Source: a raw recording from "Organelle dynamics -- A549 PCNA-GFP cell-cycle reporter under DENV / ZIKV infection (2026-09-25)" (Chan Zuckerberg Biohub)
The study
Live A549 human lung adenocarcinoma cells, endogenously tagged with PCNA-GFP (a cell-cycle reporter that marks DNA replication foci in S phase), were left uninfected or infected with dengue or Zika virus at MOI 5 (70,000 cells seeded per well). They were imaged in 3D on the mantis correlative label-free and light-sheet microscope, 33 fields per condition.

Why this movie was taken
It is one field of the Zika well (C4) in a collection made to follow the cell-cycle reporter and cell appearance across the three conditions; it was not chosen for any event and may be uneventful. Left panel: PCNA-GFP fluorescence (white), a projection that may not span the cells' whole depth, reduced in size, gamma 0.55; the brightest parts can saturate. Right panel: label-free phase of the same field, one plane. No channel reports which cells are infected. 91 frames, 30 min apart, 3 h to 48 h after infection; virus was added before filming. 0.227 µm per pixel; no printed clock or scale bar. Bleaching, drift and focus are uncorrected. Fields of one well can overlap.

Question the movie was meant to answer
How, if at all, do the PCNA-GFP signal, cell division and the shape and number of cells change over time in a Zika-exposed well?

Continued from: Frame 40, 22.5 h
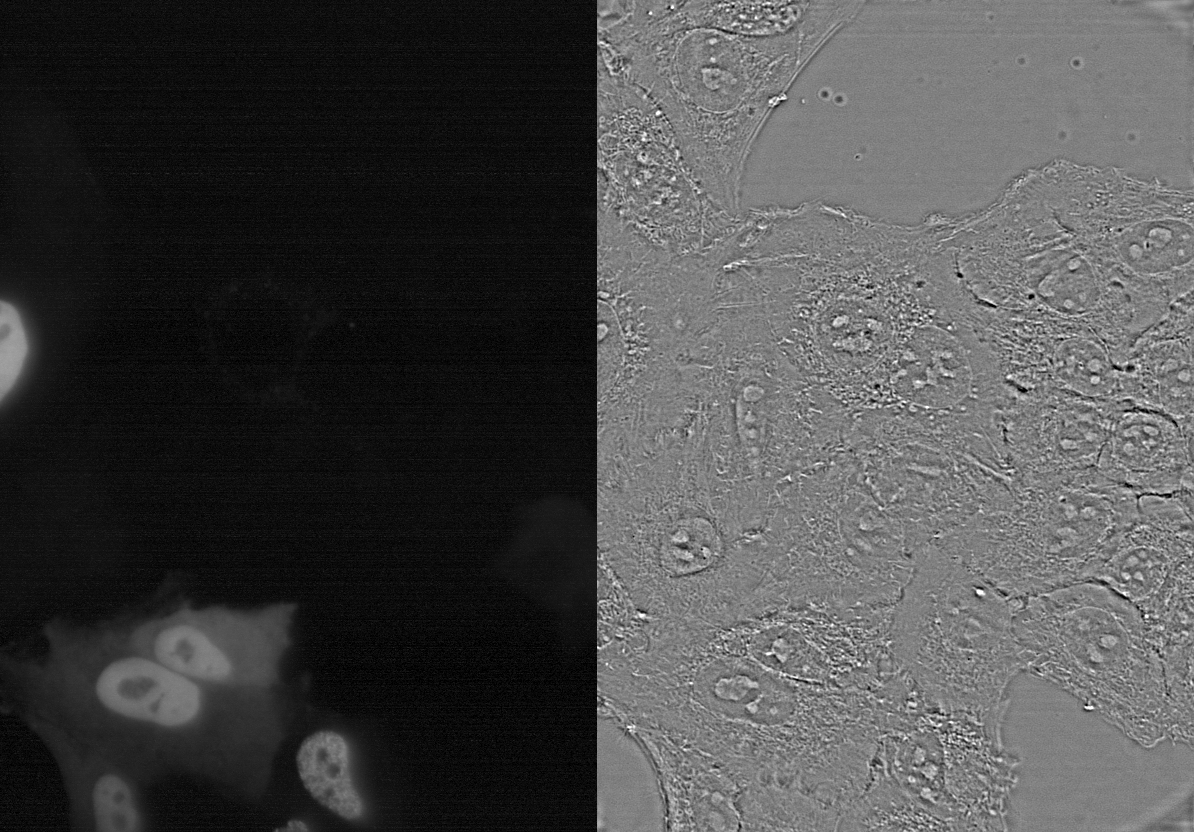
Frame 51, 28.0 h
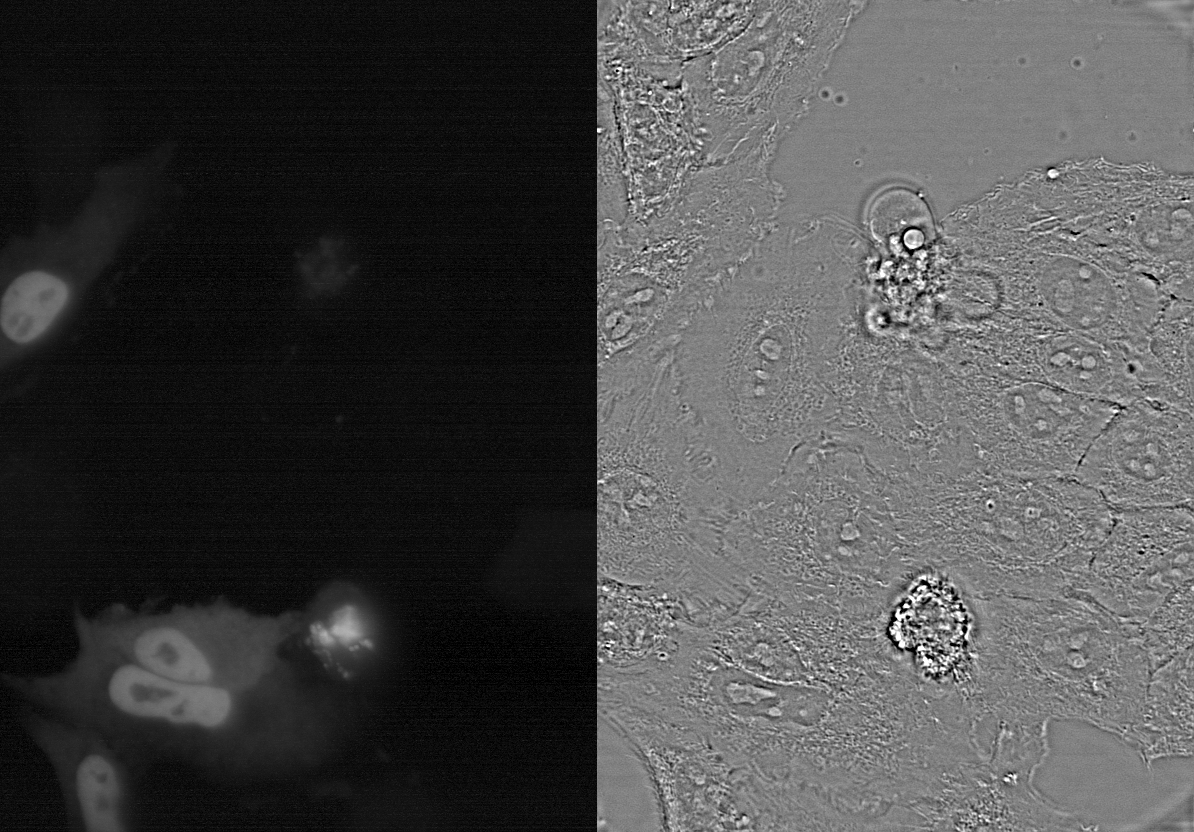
Cell death has begun, while division continues. The granule-rich untagged pair of nuclei is replaced at 24 h by one large blebbing mass, so this was probably a single binucleate cell collapsing; by 24.5 h it is a compact ball with its faint fluorescent puncta clustered inside. By 28 h large clear blebs swell from it, suggesting apoptosis-like contraction and then membrane failure. Its earlier granule dispersal therefore did not mean lasting recovery. The lower S-phase cell still has punctate nuclear PCNA at 26 h, but by 26.5 h it is a blebbing mass whose PCNA forms bright, irregular clumps, more like nuclear collapse than replication foci. About 10 h after its foci appeared, without a visible coarse late-S stage, it probably died before or soon after finishing replication. Zika can kill cells by this time in other systems, but stress or phototoxicity could also explain these deaths.

The upper tagged cell goes through mitosis, little more than an hour after losing its foci. PCNA is still nuclear at 23 h, fills the cell at 23.5 h, as after nuclear-envelope breakdown, surrounds a dark band that fits aligned chromosomes at 24 h, and re-enters a nucleus from 24.5 to 25 h as the cell blebs and spreads. The sister is out of view. An untagged cell in the upper group rounds with retraction fibres at 24.5 h and flattens by 25 h, probably another mitosis. The presumed sisters remain even.

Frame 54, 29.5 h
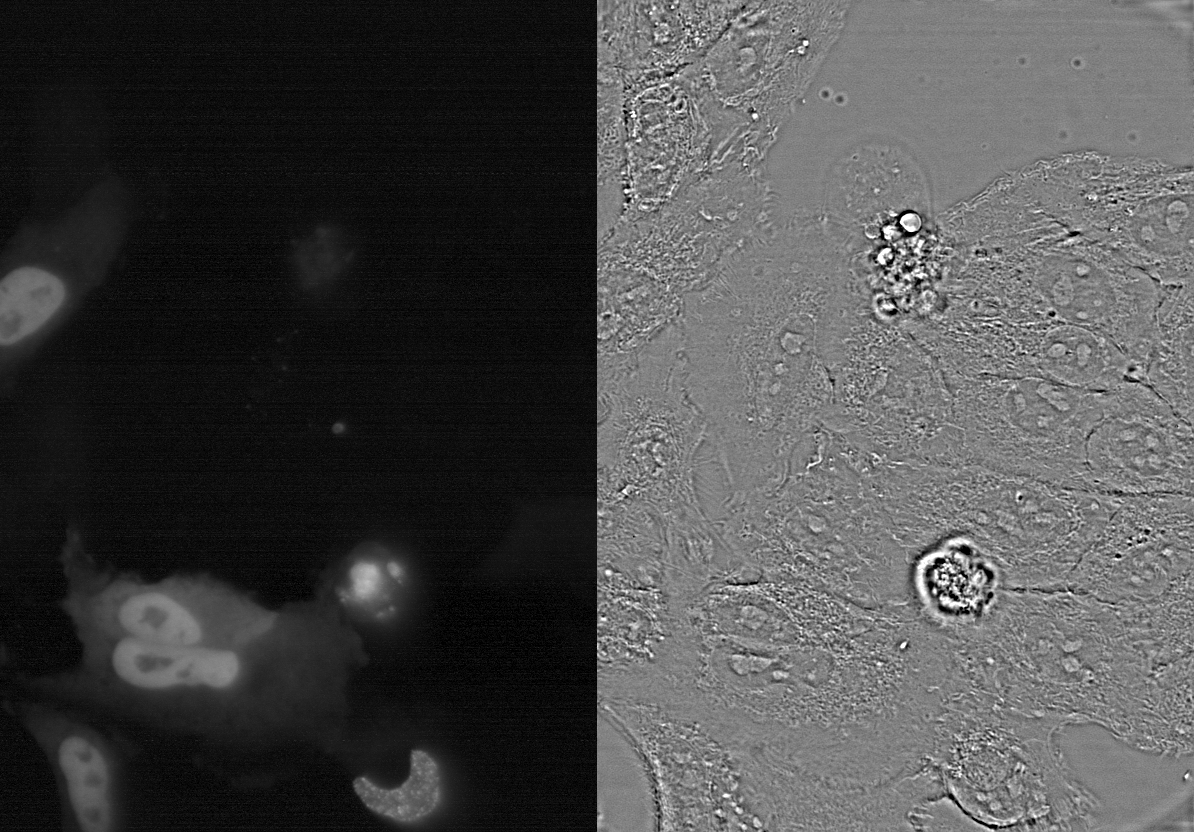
The two dying cells are now past recovery. The former S-phase cell shrinks from an irregular mass into a compact ball, and its PCNA resolves into one dense clump with smaller bodies around it. This suggests nuclear fragmentation, as in apoptosis, and strengthens the reading of death. The large bleb on the upper dead cell widens while its outline fades, probably as the membrane fails.

Meanwhile a tagged cell moves in at the lower edge, already replicating. Its PCNA is punctate, but its nucleus is bent into a crescent around a rounded cytoplasmic region. In other human cells Zika gathers ER into a large compartment beside the nucleus (PMC13517270), which might press on it, so infection is plausible. A vacuole, organelle crowding or external squeezing could do the same.

At the left edge a faintly fluorescent cell divides. It draws in onto retraction fibres at 28.5 h with no clear nucleus, and at 29 h is two blebbing halves with a boundary between them. By 29.5 h the visible daughter has flattened around a small new nucleus, with a refractile rod beside it that is probably the midbody. Mitosis thus continues after the first deaths. The three lower tagged nuclei stay even, without foci, while PCNA-positive cytoplasm spreads toward the dead cell.

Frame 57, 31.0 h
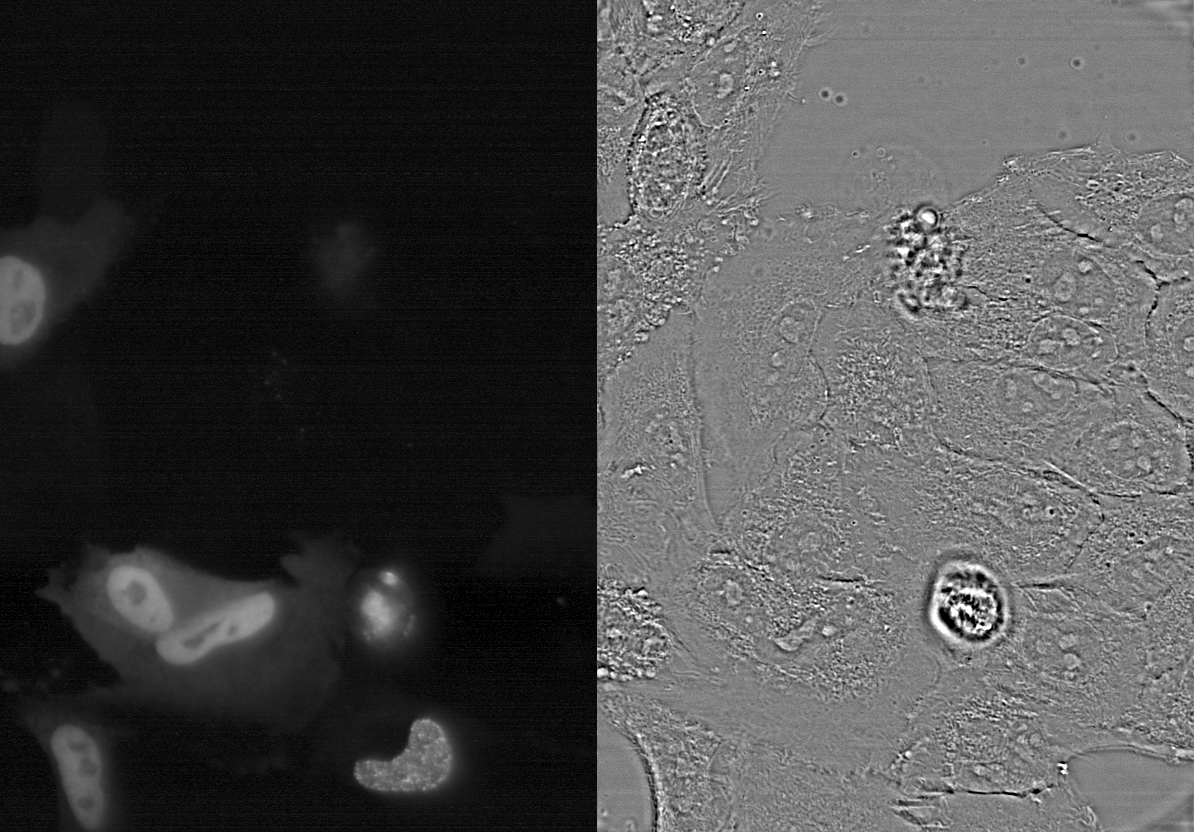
The tagged cell at the lower edge is still replicating, and its crescent nucleus is relaxing. The deep notch opens into a shallower bend as the cell flattens, while PCNA stays in many distinct foci. A nucleus that reshapes this easily favours squeezing or cell crowding over a fixed compartment, so I now hold my infection suggestion more loosely, though a Zika replication compartment could also change shape.

The tapered cell, the bright cell now pressed beneath it and the lowest tagged cell all keep even PCNA, without foci. The bright cell's nucleus swings by roughly 30 degrees and drifts away from its neighbour's flank, while its faint PCNA-positive cytoplasm pushes a ruffled margin toward the dead cell. The same cytoskeletal forces probably drive both.

The dead former S-phase cell stays a compact ball with a PCNA clump and small satellite bodies, so the remnant has not been cleared. The other corpse's bleb fades almost away, consistent with lost membrane integrity. In the upper group, a compact, granule-rich and faintly fluorescent cell lies against the tagged cell that divided near 24 h; its fate is unclear. I see no new division.

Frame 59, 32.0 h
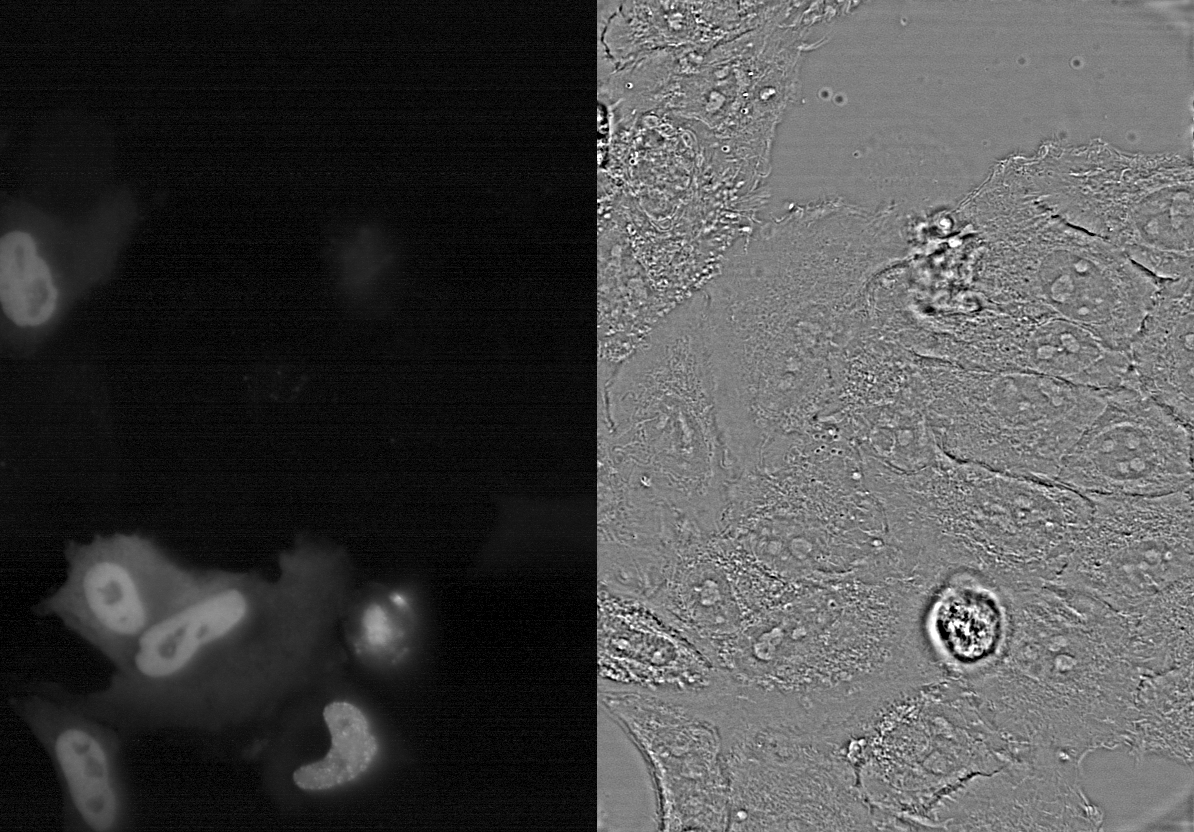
The replicating tagged cell at the lower edge contracts abruptly without leaving S phase. At 31.5 h it draws into a granular mass on retraction fibres, then respreads by 32 h. Its nucleus narrows but retains PCNA throughout, so this is actomyosin-like contraction, not mitosis. Its foci are weaker against a more even nucleoplasm at 32 h, probably because the cell's changing thickness and focus blur them; clamp unloading near the end of S phase is possible but not shown. The nucleus keeps its deep bend, so my report that it was relaxing was premature, and the infection question stays open.

In the upper group, the compact granule-rich cell loses its sharp outline from 31.5 h where it meets the tagged cell beside it. The tagged cell's PCNA-positive cytoplasm extends along that cell's flank, so the two are overlapping or one is beginning to wrap the other, rather than the granular cell simply respreading. The three other lower tagged nuclei remain even for PCNA, and the two corpses persist uncleared.

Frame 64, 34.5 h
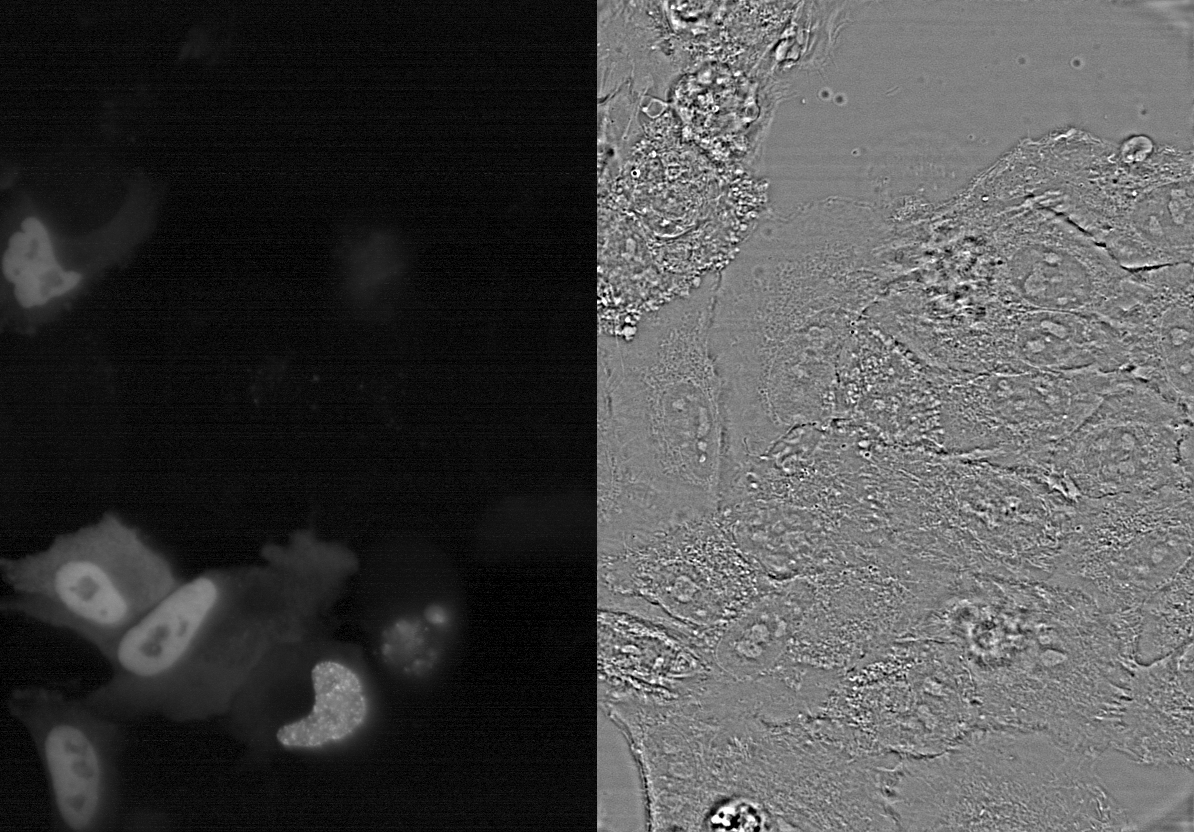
The dead former S-phase cell changes from a compact apoptotic-like ball into a looser remnant. It keeps its dense, refractile outline through 32.5 h, breaks up at 33 h and is low in contrast by 33.5 h, while its central PCNA clump dims into fragments. Membrane rupture with leakage of soluble protein, as in secondary necrosis, would do this, but a remnant lifting out of focus would look similar.

The crescent-nucleus cell is still replicating: its foci sharpen from 33 h and are bright and numerous by 34.5 h.

A cell in the upper group collapses abruptly into a blebbing mass at 33.5 h and stays rounded and granular, possibly a third death, though contraction here has reversed before. The tagged nucleus beside this group, in the cell born near 24 h, becomes angular and lobed while retaining PCNA. Its cytoplasm now curves around the rounded, PCNA-poor granular neighbour, so the nucleus is probably being squeezed as one cell wraps or overlaps the other. A dense, vacuolated round cell enters at the lower edge, its fate unclear. The other lower tagged cells still lack foci.

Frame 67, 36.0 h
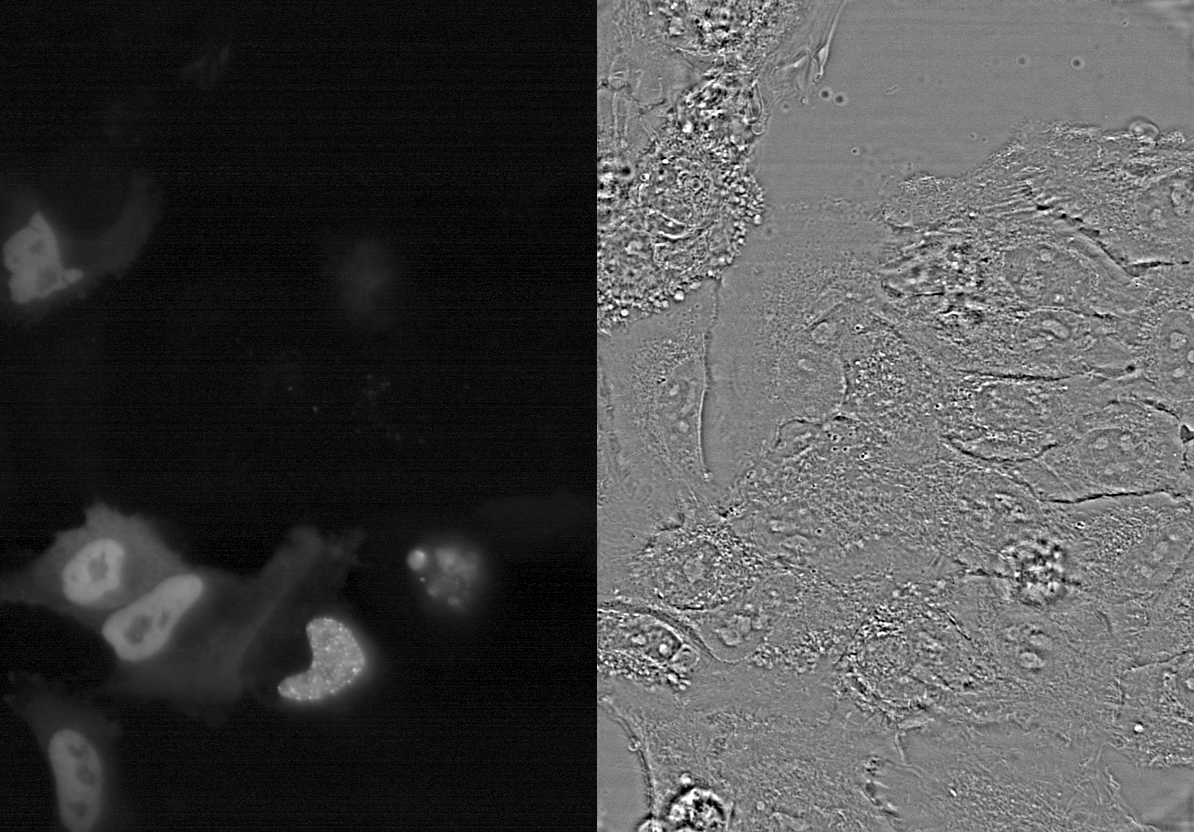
The crescent-nucleus cell is advancing through S phase. Its PCNA foci become more unequal, with larger, brighter spots by 35.5 to 36 h, several at the nuclear edge, so clamps are probably shifting toward later-replicating chromatin. The notch has now lasted over 6 h while granules ring the nuclear region. This favours something persistent pressing on the nucleus, such as a vacuole, crowded organelles or a Zika replication compartment, though none is identified.

The dead former S-phase cell is not dissolving: its remnant condenses into a rounder, refractile cluster, and its PCNA-bearing fragments brighten as one swings around the main mass. Focus, rather than lysis, therefore probably explains its earlier loss of contrast.

The collapsed upper-group cell loses its round shape by 35 h and lies elongated, so death is uncertain. The vacuolated cell below stays dense and blebs, and is probably dying. The three even tagged cells show no foci; the tapered cell's nucleus reorients while the lamella of the bright cell beneath it narrows. No mitosis is evident.

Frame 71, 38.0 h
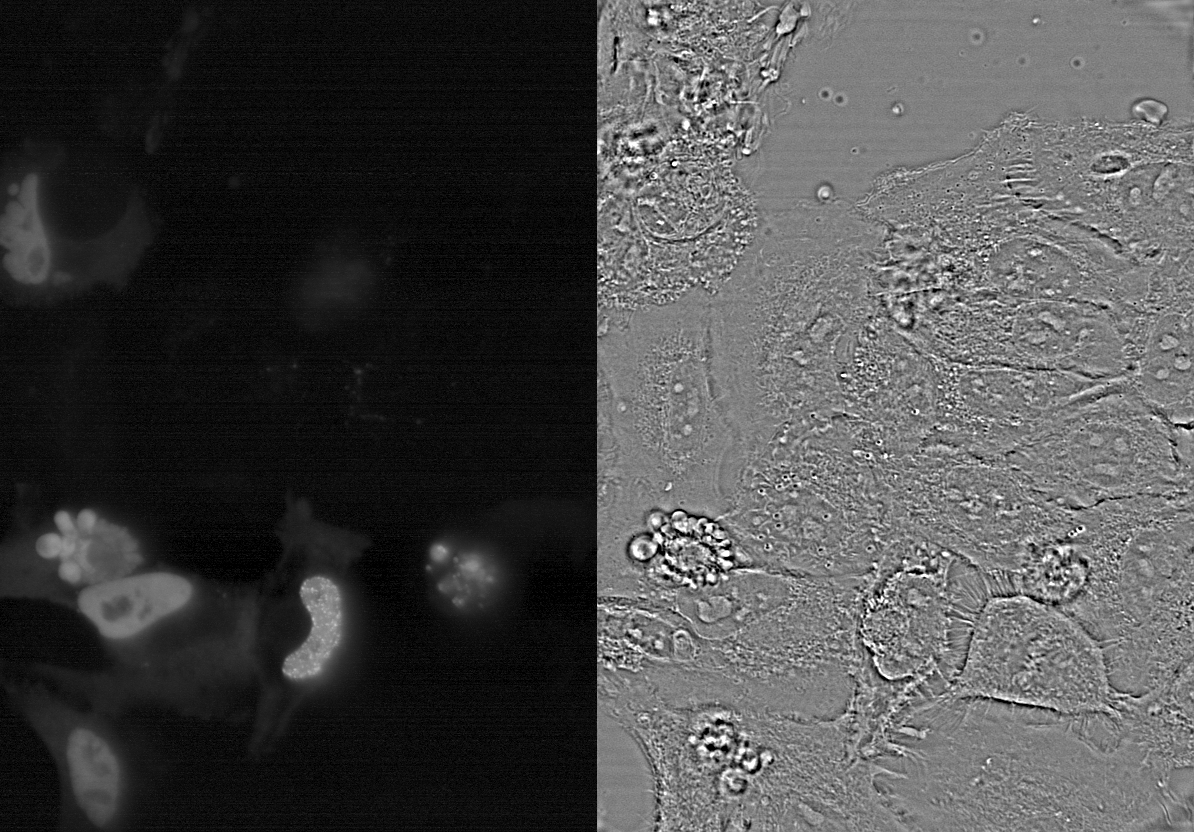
A fourth likely death strikes one of the presumed sisters, the tapered cell, abruptly. Through 37.5 h it keeps an even PCNA nucleus while its margin retracts into spikes. By 38 h it has collapsed into a mass with large PCNA-filled blebs, and its nucleus no longer stands out. PCNA has probably escaped a failing nuclear envelope as actomyosin squeezes out blebs, as in apoptosis. Mitosis could also disperse PCNA, but such large blebs and the lack of any foci since 3 h argue against it. If this is death, S phase is not required for it; its cause remains unknown.

The crescent-nucleus cell still replicates over 8 h after entering view, with many foci, as its nucleus narrows and its cell contracts. Its untagged neighbour pulls into a polygon on retraction fibres by 38 h; its nuclear outline and nucleoli had been fading from 37 h, which favours mitosis over simple contraction. The tagged nucleus in the upper group becomes thinner and more lobed, with its cytoplasm curved around the rounded PCNA-poor neighbour, so that cell, enclosed or overlapping, is probably what deforms it. The vacuolated cell is now a cluster of rounded bodies, supporting death.

